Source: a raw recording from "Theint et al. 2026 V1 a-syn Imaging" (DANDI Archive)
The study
Lewy body dementias involve alpha-synuclein aggregates in cortical neurons and impaired visual perception. The authors inject primary visual cortex (V1) of Thy1-jRGECO1a mice with alpha-synuclein pre-formed fibrils, which seed aggregates, or with a control solution, and image the awake mice through a cranial window over the following months.

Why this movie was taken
It is one of many recordings collected to compare spontaneous and visually evoked activity. Here the awake, head-fixed mouse faces a black screen 2 months after injection; no stimulus is given. The file does not say which injection it received. Two-photon imaging, upper layers of V1. jRGECO1a brightens in neurons and their processes when they fire; aggregates are not reported. Left: fluorescence, fixed contrast. Right: same field, rise above each pixel's 30th percentile (dF/F, black 0%, white +86%), smoothed; its faint flickering grain is photon noise. A 59.6 s excerpt, 150 frames, 0.4 s apart, each averaging 4 raw frames (10 Hz), so fast events are blurred. Pixels 1.1 µm, each panel about 410 µm wide. Rigidly aligned; motion in depth and bleaching are uncorrected. The view may be rotated or mirrored.

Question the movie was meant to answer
Which neurons are active without visual stimulation, how often and how strongly, and does alpha-synuclein pathology affect this?

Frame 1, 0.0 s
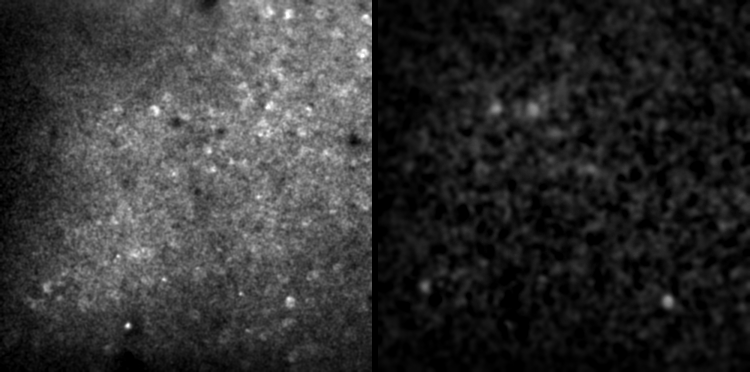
This is a patch of upper-layer V1 in an awake mouse, where excitatory neurons, mostly pyramidal cells under the Thy1 promoter, carry jRGECO1a. Spikes open voltage-gated calcium channels, and the calcium that enters binds the sensor and brightens it. In V1 of Thy1-jRGECO1a lines the signal halves in only about 0.1-0.2 s (PMC6181368), so each flash probably reports a spike or short burst within the last few hundred milliseconds. The small round bodies are somata, and the diffuse glow between them is neuropil, the mesh of dendrites and axons; the dark gaps are probably blood vessels. Even facing a black screen, awake V1 is known to keep firing, driven by recurrent input, arousal and movement. The recording asks how often and how strongly each neuron does so. Alpha-synuclein aggregates could change this by disturbing synapses or excitability, but they are invisible here and the injection is unknown.

At this moment the network is sparsely active. Two somata about 40 µm apart are clearly above their own baseline, as is one distant cell, with a fainter fourth, while neuropil is only slightly raised. Several other somata glow in raw fluorescence without any dF/F increase, so their brightness probably reflects sensor expression or resting calcium rather than current firing. One frame cannot tell whether the active cells are rising or decaying.

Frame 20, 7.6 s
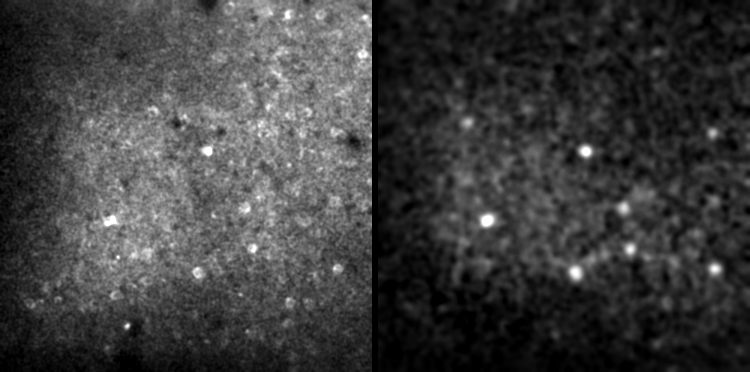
The local network has moved from sparse, staggered firing into a brief shared event. For the first seven seconds neurons mostly take turns. One of the initially active pair strengthens at 0.4 s and then fades, another neuron produces a strong transient from 2.4 s that is gone by 3.6 s, and the distant cell active at the start brightens again by 6.4 s. A central neuron fires strongly alone at 5.6 s and is quiet by 6.4 s.

The shared event starts at 7.2 s, when neuropil brightens and about six somata rise together, the same central neuron among the strongest. By 7.6 s about eight well-separated somata are active and the neuropil glow has grown, mostly around the central cells. Calcium is therefore probably rising in many dendrites and axons too, as expected when shared synaptic input reaches a population. A faint strand near two active somata may be a neurite. Many other somata stay silent, so recruitment is selective.

Arousal or a movement could supply this drive, but behaviour is not recorded.

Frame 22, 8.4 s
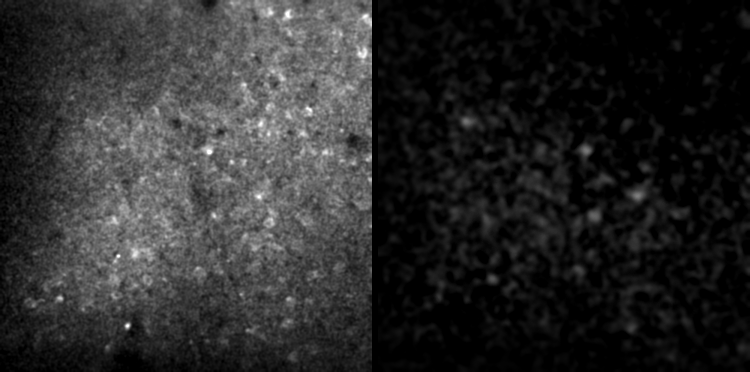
The shared event is collapsing, and the local network is returning toward quiet. All of the somata recruited at 7.6 s have dimmed by 8.0 s. By 8.4 s only faint signal remains in a few, and the neuropil glow has largely gone. Without further spikes, pumps and exchangers clear calcium and jRGECO1a releases it, so this is probably the tail of a brief burst. The cells do not dim equally: one of the two brightest falls steeply within 0.4 s while the central one fades more gradually, perhaps because it fired longer.

Two other spots become active at 8.0 s, one central and one about 20 µm from an already active cell, and both are weaker at 8.4 s. They are probably late-firing neurons, or processes of such cells. Silent cells elsewhere keep their places and contrast, so the fading follows the end of firing rather than a change of focus.

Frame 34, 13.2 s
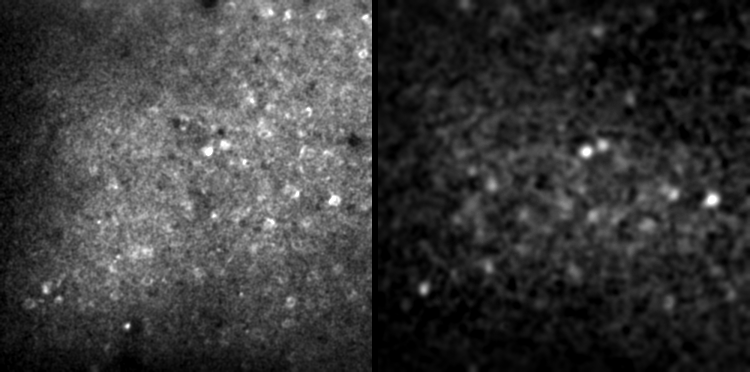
The network falls quiet and then fires together again, about 5.6 s after the first shared event. One neuron fires strongly at 9.6 s, but by 10.0-10.8 s almost no soma is above baseline and the neuropil is dark. At 11.2 s several scattered cells fire, one very strongly. They are fading at 11.6 s and mostly quiet by 12.4 s, so this is again sparse firing without broad drive.

The second event builds in two steps. At 12.8 s about five dispersed somata brighten, led by a peripheral neuron that was faintly active at 12.4 s, while neuropil is still nearly dark. At 13.2 s neuropil brightens broadly and the set of strong cells widens, as the peripheral leader is already dimming. A few local cells therefore fired before most dendrites and axons filled with calcium, perhaps as recurrent input spread or arousal-related drive grew. One of the brightest at 13.2 s is the central neuron that also fired at 5.6 s and in the first event, so this cell is recruited repeatedly.

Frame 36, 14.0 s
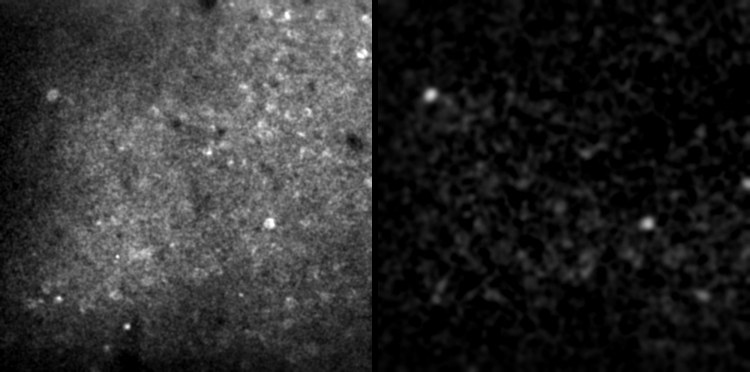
The second shared event breaks up within 0.8 s, and firing returns to scattered single cells. The neuropil glow has about halved by 13.6 s and is low by 14.0 s, so the widespread dendritic and axonal activity was brief. Of the two neighbouring central neurons, the brighter stays strong at 13.6 s and has fallen to a weak signal by 14.0 s, consistent with calcium clearance once firing stops.

One neuron, only faintly raised at 13.2 s, becomes the strongest at 13.6 s and is already dimming by 14.0 s. It may be a late recruit or firing independently. A distant, previously quiet cell lights up at 14.0 s, and another at the field's edge has been active since 13.6 s.

One of the brightest cells at 13.2 s keeps only about a quarter of its signal 0.4 s later. That is ordinary for this sensor in Thy1 mice, where half-decay is 0.1-0.2 s (PMC6181368), so its firing had simply stopped.

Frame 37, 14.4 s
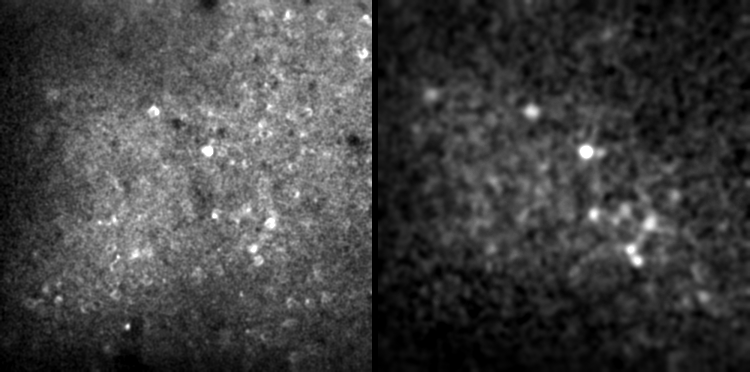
A third shared event begins, only 1.2 s after the second, so the scattered firing at 14.0 s was a brief lull; the two bursts may be pulses of one longer active or aroused period. Within 0.4 s at least six somata rise clearly, most clustered within roughly 150 µm, and the neuropil brightens broadly around and beyond them, a little more than in the second event. This again suggests shared synaptic drive reaching selected neurons.

The strongest cell is the central neuron of the first two events, which goes from weak signal to the top of the scale, probably with a new burst of several spikes. Its repeated recruitment suggests that it couples strongly to whatever drives the population. The cell already active at 14.0 s stays bright, and a faint strand running from it toward a newly active adjacent pair may be a neurite. The edge cell and the distant cell active at 14.0 s both dim, so their firing did not follow the shared drive.

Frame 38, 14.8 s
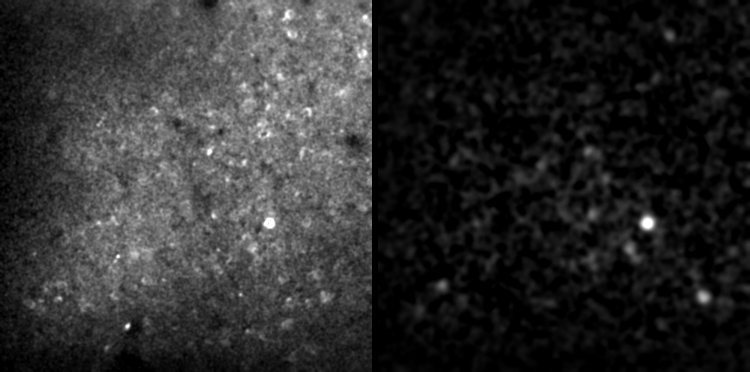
The third shared event collapses within 0.4 s, leaving one neuron firing strongly while its neighbours fall quiet. The neuropil glow is almost gone, so the widespread calcium rise in dendrites and axons was again brief. The central neuron that was strongest keeps a weak signal, the adjacent pair is faint, and the recruit farther out is back near baseline. With a sensor that halves in 0.1-0.2 s, this is the decay expected if the shared drive stopped soon after 14.4 s.

The exception is the neuron already active at 14.0 and 14.4 s, which climbs to the top of the scale. It has now stayed bright since 13.6 s, so it probably fired further spikes, outlasting or acting independently of the shared drive. The faint strand beside it is no longer visible, so its identity as a neurite remains unsettled. A more distant cell, faint at 14.4 s, also strengthens, and a few others appear weakly.

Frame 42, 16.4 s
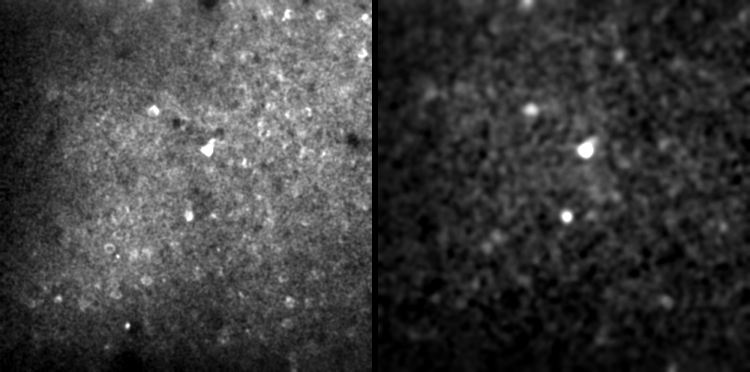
The network rests for over a second, then fires together a fourth time, 2 s after the third event. At 15.2-16.0 s only weak, scattered activity remains: one peripheral neuron rises at 15.2 s, a pair near the field's edge glows faintly at 15.6-16.0 s, and neuropil stays low.

Within the next 0.4 s, three somata spaced roughly 75-80 µm apart light up and neuropil brightens broadly, again suggesting shared input or arousal reaching selected cells. The strongest is once more the central neuron, now active in all four shared events, and the recruit on its far side also fired in the third. The third recruit was at most weakly active before. Membership therefore overlaps between events without being fixed. The central neuron's tapering extension may be a calcium-filled proximal dendrite or an overlapping neighbour.

The neuron saturated at 14.8 s has lost most of its signal by 15.2 s and is near baseline by 15.6 s, as expected for calcium clearance after its burst.

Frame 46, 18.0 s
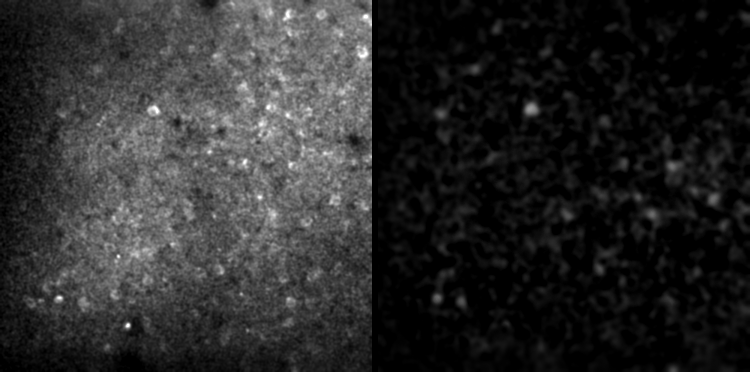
The fourth shared event winds down over about 0.8 s, and the local network returns to quiet. The neuropil stays patchily raised at 16.8 s and is low by 17.2 s, so population-wide input has probably subsided. The three recruits dim unevenly: one has fallen to a weak signal by 16.8 s, while the central neuron and the third recruit stay strong then and drop at 17.2 s. The central neuron's tapering extension disappears before its soma dims fully, leaving its identity unresolved.

A neuron about 190 µm from the central one fires late. It rises sharply at 16.8 s, stays near the top of the scale through 17.2 s, remains strong at 17.6 s and is near baseline by 18.0 s. Because the sensor would fade within one frame interval, this plateau probably reports about a second of sustained spiking that outlasts the shared drive.

The recruit that faded first brightens again at 17.6-18.0 s without shared neuropil activity, so it probably fires independently here.

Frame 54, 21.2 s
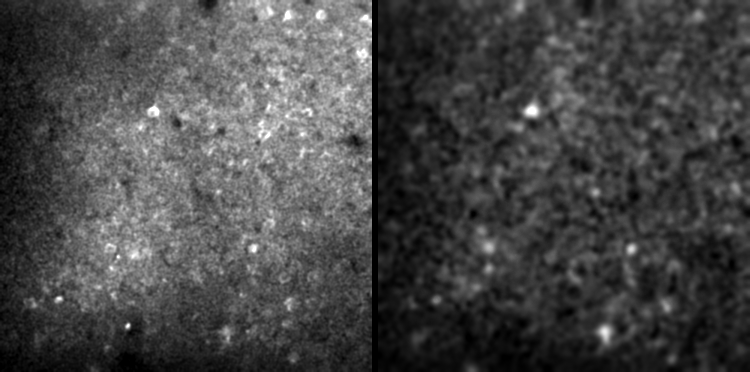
The local network passes from near silence through scattered firing into a fifth shared event, 4.8 s after the fourth. At 18.4 s almost nothing is above baseline. Neurons then fire in overlapping turns: one fires strongly at 18.8 s, a central cell is bright by 19.2 s and fading by 20.0 s, and another climbs from 19.6 s to a peak at 20.0-20.4 s and has dimmed by 20.8 s. Two further cells flash strongly at 20.4 s.

Neuropil builds over 0.8 s, from a slight rise at 20.4 s to a strong, field-wide glow at 21.2 s that exceeds all earlier events. Synaptic input or arousal was probably recruited gradually. Few somata match it: one about 35 µm from the earlier peak cell is active at 20.8-21.2 s, and a distant soma and a small group join at 21.2 s. Many active processes may belong to neurons outside this plane.

The strongest soma fired at 19.2-20.0 s, was silent at 20.8 s and fires again now. Given the sensor's fast decay, these are probably two separate bursts.

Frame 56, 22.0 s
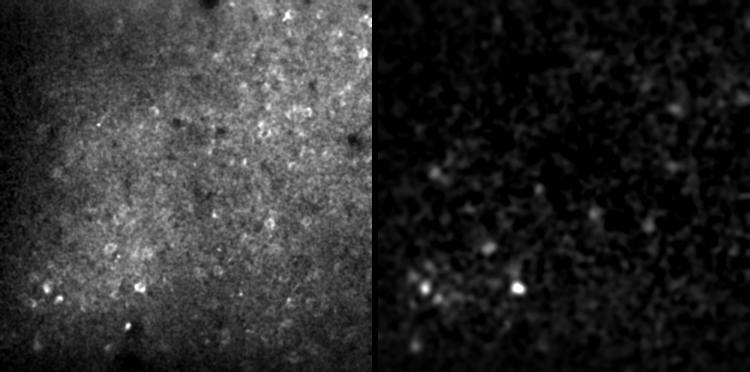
The fifth shared event ends within 0.8 s, and firing shifts to a few separate neurons. Neuropil has more than halved by 21.6 s and is low by 22.0 s, so shared dendritic and axonal activity has probably subsided. A distant soma recruited at 21.2 s fades in steps, as expected from calcium clearance. The strongest soma of the event stays bright at 21.6 s and is near baseline by 22.0 s, so it outlasts the neuropil peak only briefly.

As neuropil dims, peripheral neurons become active in turn. One peaks at 21.6 s and is fading by 22.0 s, while another about 60 µm away is faint at 21.6 s and strong by 22.0 s. This order favours separate short bursts. A third neuron, about 100 µm from the second, goes from near baseline to the strongest signal within the same 0.4 s. Silent cells around it keep their contrast, so it probably fired rather than entered focus.

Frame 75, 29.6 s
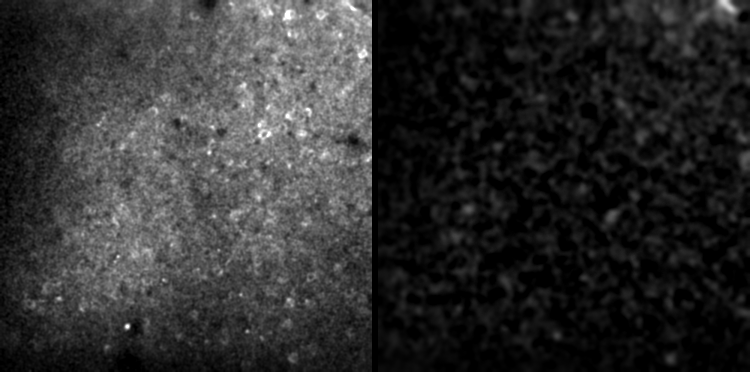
The local network enters its longest lull so far: for more than seven seconds neurons fire sparsely and asynchronously, and neuropil stays near its floor without any shared event. The strongest neuron at 22.0 s dims over the next 0.8 s and is near baseline by 23.2 s, as expected if its burst ended and calcium was cleared. One peripheral neuron active at 22.0 s signals again at 25.6 s, and another cell flashes strongly at 24.8 s.

At 27.2 s, one central cell and two others about 40 µm apart brighten while neuropil stays dark, so no broad drive is evident. Another neuron rises to a peak at 28.0 s. At 28.8 s the soma that was strongest in the fifth event fires alone, showing that it does not need the shared drive.

By 29.6 s somata are nearly quiet and neuropil rises only slightly. A bright, curved signal appears at the field's edge for one frame. Nearby cell rings stay in place, so this is probably a brief calcium rise in a dendrite or axon, though its origin at the edge cannot be traced.

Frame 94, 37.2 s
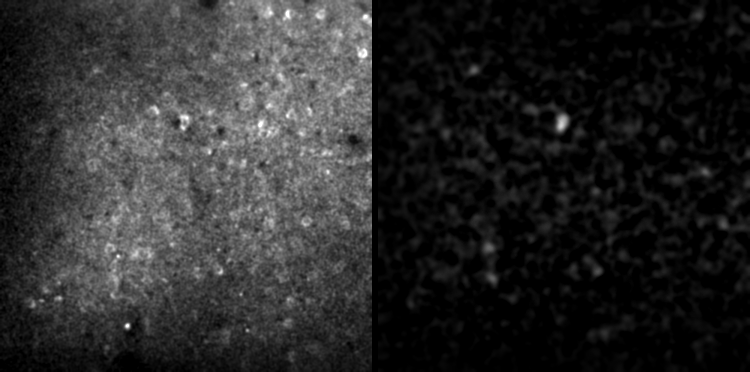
The local network leaves its lull with two shared events 1.6 s apart, followed by strong firing in a few neurons. Neuropil is at its darkest at 30.8 s. A few cells fire at 31.2 s, and two separated somata are active at 31.6-32.0 s, without broad drive.

At 33.6 s a sixth shared event brightens neuropil across most of the field, as much as the second did, yet only about six somata stand out and none saturates. Widespread input may here drive few local cells to fire strongly. It is over by 34.8 s, while one neuron fires on late at 34.0-34.4 s.

A seventh event starts at 35.2 s with broad neuropil and dispersed somata. At 35.6 s neuropil is still raised and about eleven somata are active, including the recurring central neuron, so recruitment follows the onset. By 36.0 s neuropil has subsided and two neurons about 35 µm apart remain strongest. The brighter fires a single peak and dims at 36.4 s. The other, beside a probable vessel, peaks again at 36.8 s and stays active at 37.2 s, suggesting repeated bursts.

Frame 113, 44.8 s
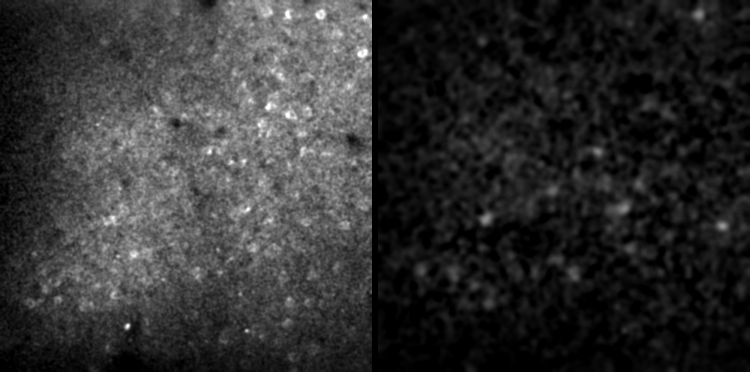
The local network falls back to mostly sparse firing, broken by several weak, brief neuropil rises. The neuron beside the probable vessel is near baseline by 38.0 s. Its ring can be made out when it is silent and its vessel keeps its dark profile, so its strong signal was firing, followed by calcium clearance.

Neuropil rises weakly at 39.6 s with two strong somata, falls to its floor at 40.0 s, and rises again at 40.4-40.8 s with other neurons active. These are therefore two separate small episodes. A peripheral neuron then stays near the top of the scale from 41.2 to 42.0 s without broad drive, which implies sustained spiking. At 42.4 s neuropil is dark, and at 42.8 s another weak rise accompanies one strong peripheral cell.

One neuron fires strongly at 43.6-44.0 s and is fading at 44.8 s. The corner neuron strong at 39.6 s fires again at 44.0 s and still signals at 44.8 s, as modest neuropil and scattered somata rise together. Its ring is always visible, so this is repeated firing of one cell.

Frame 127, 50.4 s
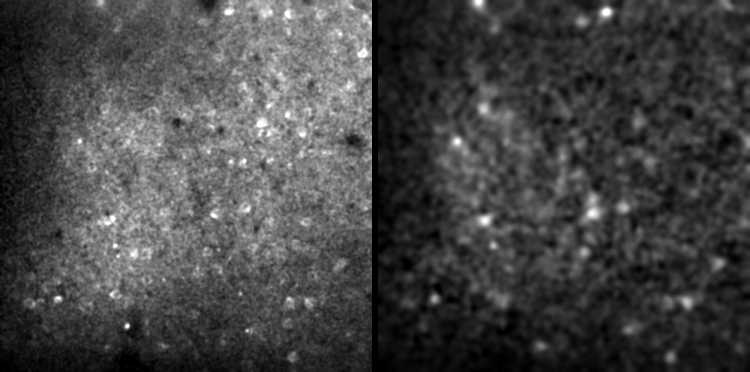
The local network moves from weak, scattered firing into a strong eighth shared event, the first in about 15 s. The modest neuropil rise at 44.8 s recedes at 45.2 s and returns at 45.6 s with different active somata, so it comes in short pulses rather than persisting. Single neurons then fire in turn. The central neuron is active at 47.2-47.6 s and near baseline by 48.8 s. Another builds from faint at 47.6 s to clear at 48.4 s and is nearly silent by 49.6 s. Neuropil pulses weakly again at 48.8 s, and the corner neuron fires once more at 49.6 s.

At 50.0 s neuropil is still low. Within a single 0.4 s step it then brightens across almost the whole field, second only to the fifth event so far, and more than ten dispersed somata stand out. Such breadth and abruptness suggest shared synaptic input or arousal. One of the strongest cells took part in the first event and was active at 44.8 s. The usually prominent central neuron is not among the recruits, so no single cell defines these events.

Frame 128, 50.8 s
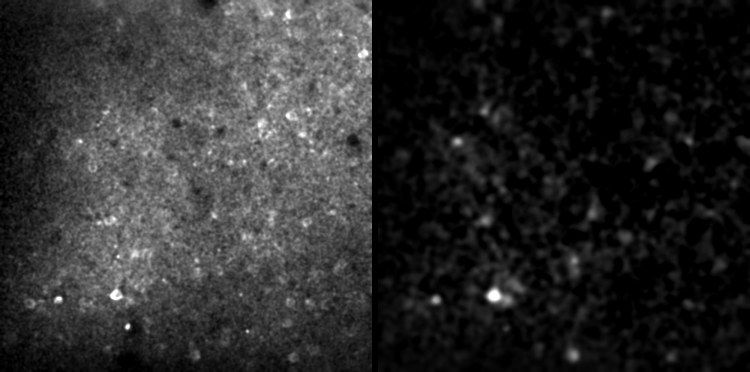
The eighth shared event collapses within 0.4 s, and strong firing narrows to one late neuron. Neuropil falls to near baseline almost everywhere, with only weak, patchy signal left around the earlier recruits, so the shared synaptic or arousal drive was probably brief. The recruited somata dim unevenly: a few keep clear signal, others are faint, and the strong cell near the field's edge has lost most of its rise.

The exception is a neuron that was only faintly raised at 50.4 s and now reaches the top of the scale. Its ring-shaped outline was already visible in place and has now brightened, favouring a real burst, as a late recruit or independently. A neighbour about 65 µm away stays active, so not every cell stopped with the neuropil. Another soma rises only now, which adds to the evidence for late firing. Silent cells keep their contrast, so the collapse reflects the end of firing and the sensor's fast decay.

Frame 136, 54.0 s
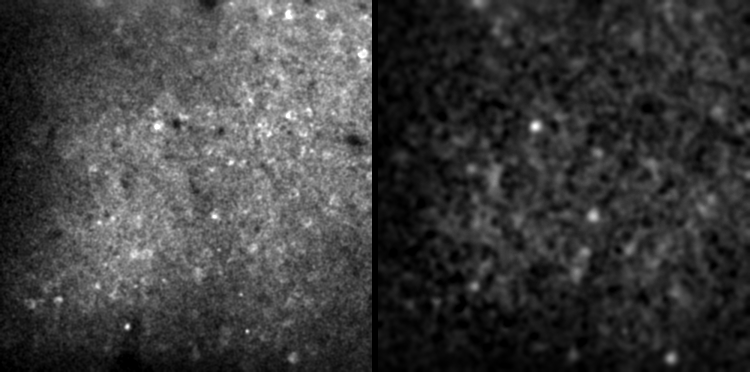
The local network falls silent after the eighth event, fires through single neurons, then begins to rise together again. The late, saturated neuron dims at 51.2 s and is quiet by 52.0 s, as expected when a burst ends and calcium is cleared. At 51.6 s tissue fluorescence reaches its lowest level so far, so dendrites and axons are quiet as well.

At 52.4 s two neurons about 35-40 µm apart are active; one is already fading at 52.8 s while the other persists, so they are not locked together. A third, about 180 µm away, strengthens from 52.4 to 52.8 s. All three are near baseline by 53.6 s.

By then a different set is firing: one neuron beside a probable vessel tops the scale, another has been strong since 53.2 s, and a distant third joins, while neuropil is only modestly raised. At 54.0 s neuropil brightens across most of the field as the distant cell and the 53.2 s cell dim. As at 12.8 s, a few somata fire before most dendrites and axons, perhaps because recurrent input is spreading.

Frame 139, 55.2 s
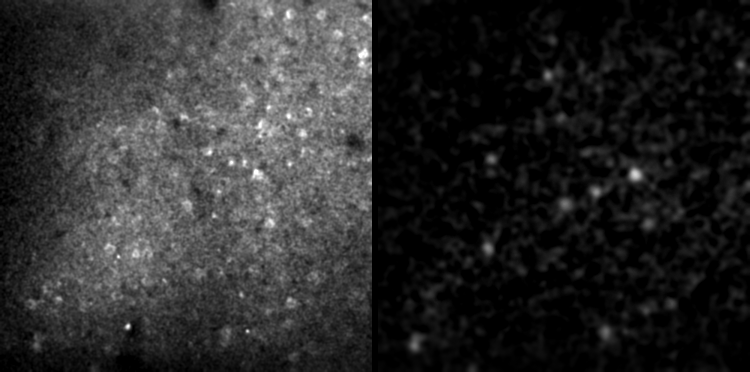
The neuropil rise at 54.0 s has grown into a ninth shared event and ended. At 54.4 s neuropil is brighter still, about as strong as in the eighth event, and at least six dispersed somata stand out, so shared synaptic or arousal drive was probably building. It persists more weakly at 54.8 s, when the set of strongly active cells has largely changed, and is low by 55.2 s. Its neuropil glow lasts at least three frames, longer than in the abrupt eighth event.

Neurons fire at different phases of it. A central one goes from weak at 54.0 s to strong at 54.4 s, then fades to near baseline by 55.2 s. A peripheral one runs about 0.4 s later, peaking at 54.8 s. Their order suggests staggered recruitment.

Two others strong at 54.4 s keep less than a fifth of their signal at 54.8 s, which the sensor's fast decay allows if firing stopped. The strongest cell at 55.2 s was near baseline until 54.8 s, so it probably fired as the drive ended.

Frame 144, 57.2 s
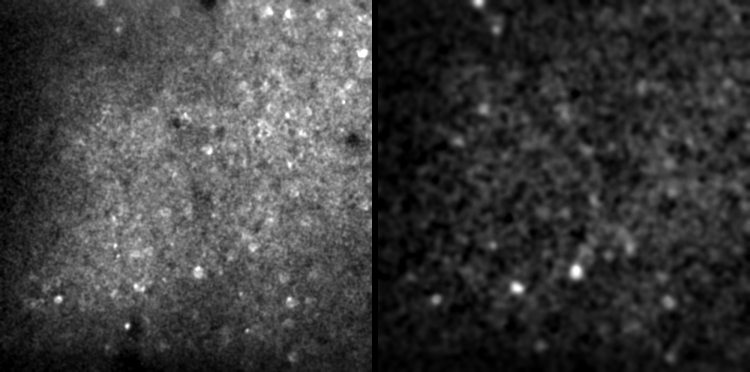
The local network passes from sparse, staggered firing into a broad neuropil rise with few strong somata. The strongest cell at 55.2 s dims by 55.6 s and keeps a fading signal at 56.0 s, favouring late firing followed by calcium clearance. Another neuron tops the scale at 55.6 s, has dropped close to baseline by 56.0 s and is quiet by 56.4 s, a clean single burst. A third remains active from 54.8 s and is strongest at 56.8 s. At 56.4 s, when neuropil is dark, it still signals clearly, so it probably fires repeatedly without shared drive.

At 56.8 s neuropil begins to rise, and at 57.2 s it brightens across most of the field and two somata about 70 µm apart become strongest. Shared synaptic or arousal-related input is probably returning as the start of a tenth event. One of the two fired in the first event and the other at 22.0 and 52.4 s, so both are known active sites. The persistent neuron dims but does not disappear, a pause that may simply separate two bursts.

